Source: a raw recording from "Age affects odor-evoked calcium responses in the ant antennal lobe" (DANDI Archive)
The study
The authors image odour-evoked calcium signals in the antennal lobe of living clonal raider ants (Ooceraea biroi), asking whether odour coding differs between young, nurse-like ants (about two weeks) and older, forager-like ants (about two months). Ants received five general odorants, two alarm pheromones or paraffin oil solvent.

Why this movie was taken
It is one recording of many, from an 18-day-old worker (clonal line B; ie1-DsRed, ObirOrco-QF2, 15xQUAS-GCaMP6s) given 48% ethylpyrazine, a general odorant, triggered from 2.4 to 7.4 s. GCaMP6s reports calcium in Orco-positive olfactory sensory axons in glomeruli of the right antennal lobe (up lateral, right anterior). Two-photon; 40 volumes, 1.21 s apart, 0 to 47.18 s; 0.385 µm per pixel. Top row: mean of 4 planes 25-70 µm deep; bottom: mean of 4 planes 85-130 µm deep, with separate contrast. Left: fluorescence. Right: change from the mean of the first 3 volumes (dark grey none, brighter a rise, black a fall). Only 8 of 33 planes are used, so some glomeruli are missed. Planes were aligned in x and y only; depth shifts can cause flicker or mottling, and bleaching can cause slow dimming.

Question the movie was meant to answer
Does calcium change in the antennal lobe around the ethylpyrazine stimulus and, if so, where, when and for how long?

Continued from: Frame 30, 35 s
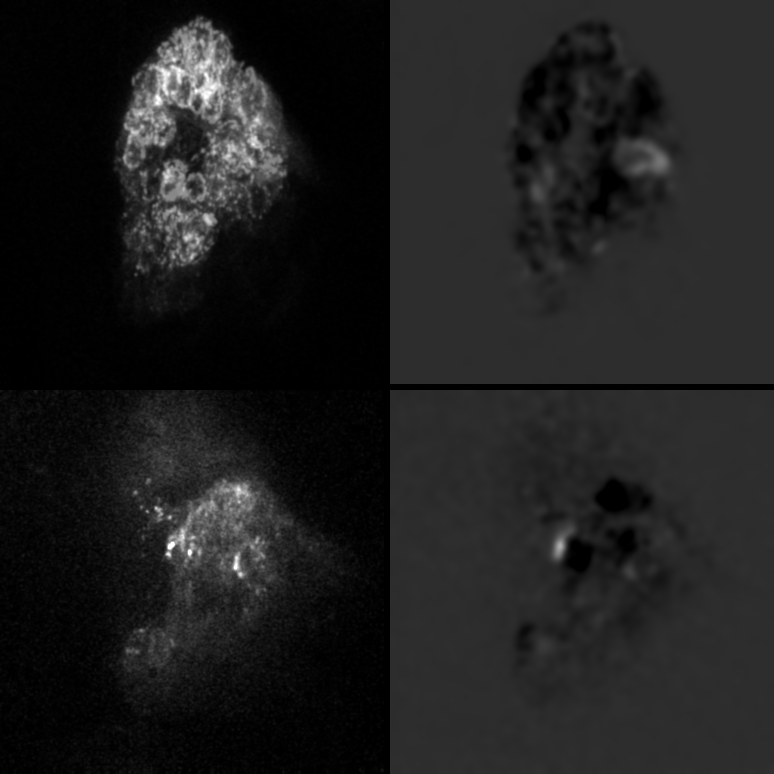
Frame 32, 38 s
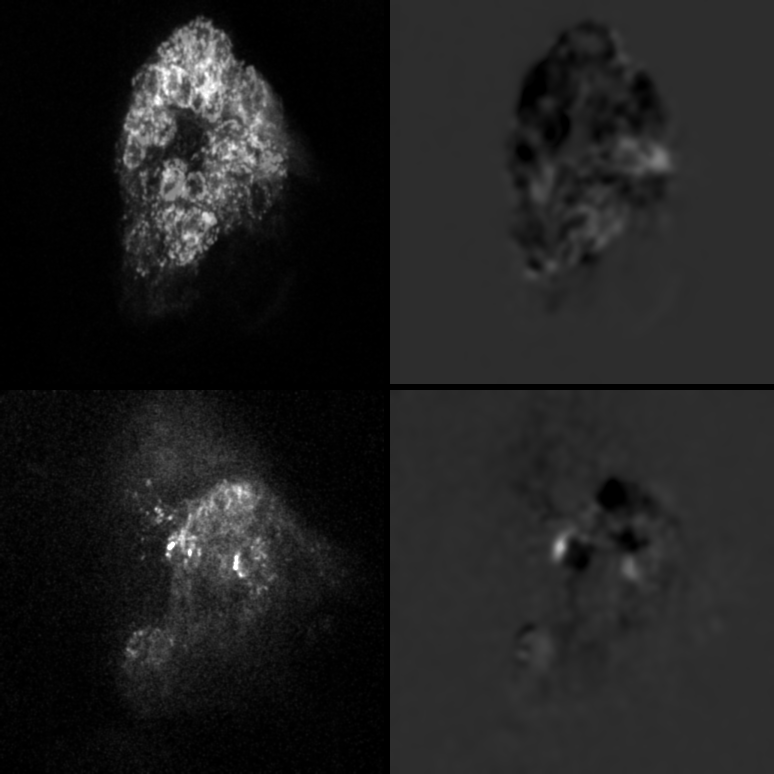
The sensory terminals at the anterior edge of the shallow lobe are still raised about 30 s after the trigger ended, but by only about 19%, roughly half the rise at 13 s. Their patch keeps its outline at 36 s, then breaks up by 38 s as its anterior end brightens and its posterior part stays weak. The unevenness coincides with streaks spreading across the medial lobe, so displaced tissue probably shapes it, on top of a response that is slowly recovering.

Those streaks grow from a small anterior-medial spot into a broad band of alternating rises and falls across several glomeruli, again more like movement than a late second input. The faint posterior patch, however, persists through all three volumes, so it does not depend only on quiet tissue; its cause remains open.

Deeper, the short axonal bar brightens with a small rise beside it, the posterior-medial rims sharpen, and the dark patches along the arc shrink slightly. Such scattered, simultaneous changes suggest another depth shift, not odour-driven calcium entry.

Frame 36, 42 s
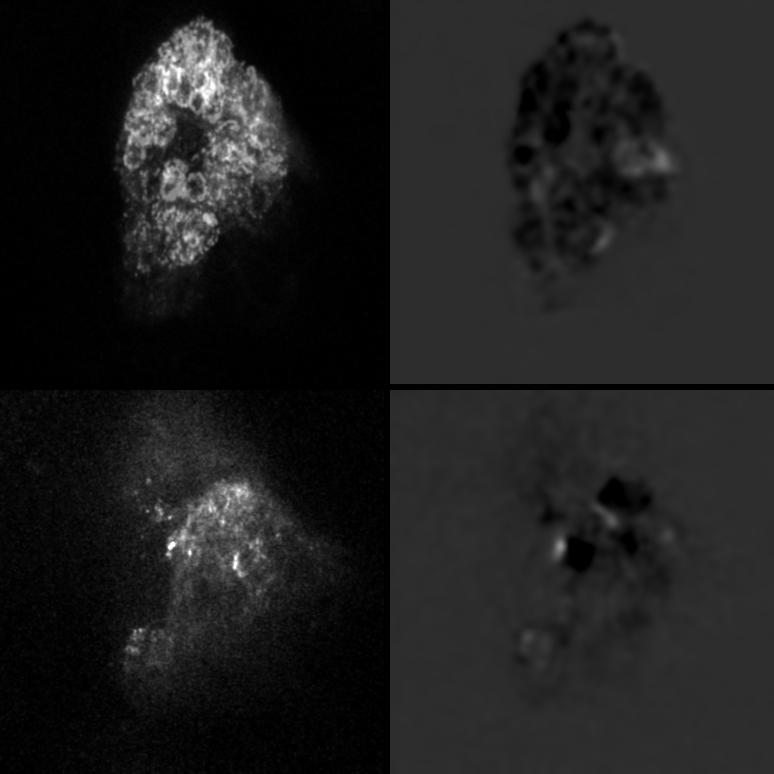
The sensory terminals at the anterior edge of the shallow lobe are losing their raised calcium, about 35 s after the trigger ended. The rise falls from about 19% at 38 s to 9% at 42 s, and it weakens relative to the rest of the lobe too, so bleaching is not the whole cause. Odour input therefore seems to be fading, either as odorant clears or as the receptor neurons stop firing. At 40 s the weakening rise separates into a dim-centred ring and a streak at its anterior end, perhaps two adjoining glomeruli with terminals concentrated at their rims. By 42 s the ring's outline blurs, but its brightness does not recover.

The broad medial band contracts to a strip by 40 s and a small anterior-medial crescent by 42 s, again like movement. The lobe-wide dark mottling deepens at 40 s, then partly eases; bleaching cannot reverse, so depth shifts must contribute. The faint posterior patch persists as a narrow streak.

Deeper, the rise beside the short bar fades and a thin line appears between dark patches on the arc, consistent with displaced axons rather than odour-driven calcium.

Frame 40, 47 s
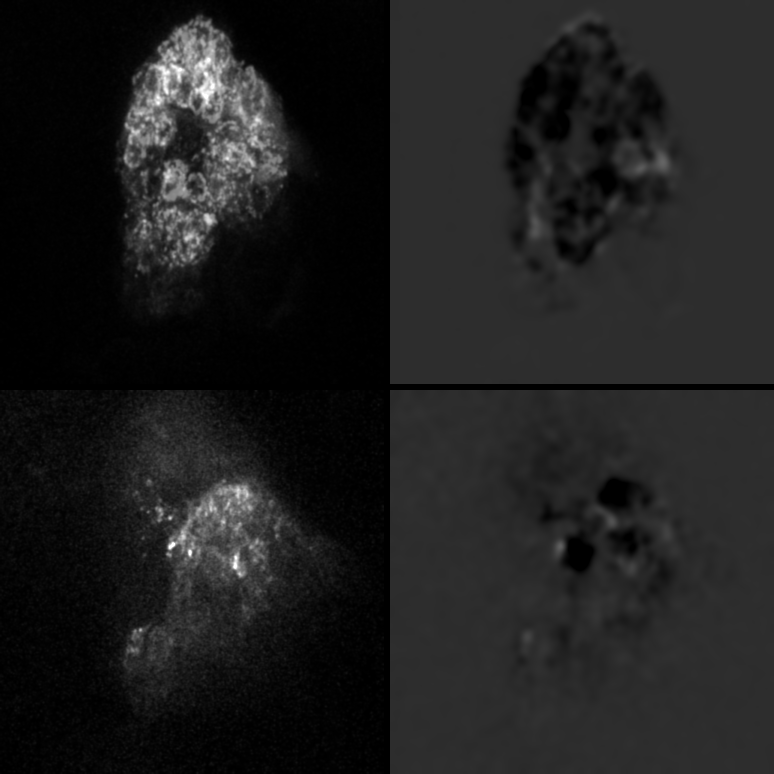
The sensory terminals at the anterior edge of the shallow lobe have largely recovered by the end of the recording, nearly 40 s after the trigger ended. Their rise is down to about 7%, from 36% at 13 s. The rest of the lobe has dimmed by about 15%, probably mostly bleaching; relative to it the terminals still stand about 25% up, compared with about 45% earlier. Calcium has therefore fallen substantially but perhaps not completely. From 44 s the remainder forms a dim-centred ring beside an anterior streak, as two adjoining glomeruli with rim-concentrated terminals might.

The anterior-medial band widens at 44-45 s and is nearly gone by 47 s, while the posterior streak strengthens and shifts medially. Tissue displacement probably underlies these changes. Deeper, the spot at the arc's posterior end fades beside a persistent dark patch, leaving no convincing sustained response.

Ethylpyrazine therefore probably recruits one or two glomeruli in these planes, from about 7 s, at full strength from 10 to 16 s, and declining most clearly after 30 s. Lingering odorant or continued firing could stretch the response; solvent and repeat trials in this ant would be needed to confirm it.

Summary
Olfactory receptor neurons in the ant's antenna send axons to glomeruli in the antennal lobe. Odorant binding opens receptor-Orco channels, and the resulting spikes bring calcium into the terminals, where GCaMP6s reports it. This is the lobe's sensory input, not its output. At rest (0 s), many glomeruli have bright rims, which reflects axon and reporter density as well as basal calcium. No clear response appears at the trigger (2.4 s). At 7 s the terminals of one or two glomeruli at the anterior edge of the shallow lobe brighten. Their rise reaches about 35% by 10 s, holds there to 16 s through quiet and mottled volumes, then falls to about 25% at 31 s, 17% at 35 s and 7% at 47 s. The rest of the lobe dims by about 15%, probably from bleaching plus depth shifts; relative to it the rise stays near 45% until about 30 s, then falls to about 25%. Deeper axons brighten briefly from 4 to 8 s at the posterior end of the arc and on a short bar, and dark patches grow later; displacement probably explains most of this.

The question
The movie answers it largely. Calcium probably rises in one or two glomeruli at the anterior edge of the shallow lobe, starting about 5 s after the trigger and lasting at least 30 s, with clear but perhaps incomplete recovery by 47 s. The change maps at 13, 18, 35 and 47 s show this best against the 0 s map. The same place shows no such rise when this ant is given ethanol or 4-methyl-3-heptanol. In another young ant given ethylpyrazine, a deep glomerulus also rises from 7-8 s and takes until about 35 s to return. The anterior-medial rise also appears with ethanol, so it is probably movement. The posterior rise and the early deep one are not established responses. Solvent and repeat trials in this ant were not examined, and responses in the unshown planes could be missed.

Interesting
1. The anterior response outlasts the trigger by tens of seconds and then declines. Odorant may linger at the antenna, or the receptor neurons may keep firing; fly receptor-neuron axons can stay raised after a sharply ended pulse (PMC5960692). The brightest terminals may also reach the detector's ceiling, hiding the true peak and any early decay. Confidence in a real rise is moderate to high, in its time course moderate. Photoionization measurements of odour delivery, antennal recordings and lower detector gain would separate these.

2. As it fades, the anterior rise resolves into a dim-centred ring and a streak (40-47 s). It could be two adjoining glomeruli, perhaps with different receptors, whose active terminals lie at the rims. Confidence is low to moderate. Single-plane imaging, an odour dose series and synaptic staining would test this.

3. At 5 s a glomerulus-sized patch of deep axons at the posterior end of the arc brightens, before the anterior terminals do, while the lateral end of the arc begins to darken, reaching about a fifth below baseline by 13 s and a third by 32 s. Axon displacement is likeliest for both; an early odour input, or falling basal calcium through presynaptic inhibition, is speculative. Full three-dimensional registration comes first, then blocking GABA receptors.

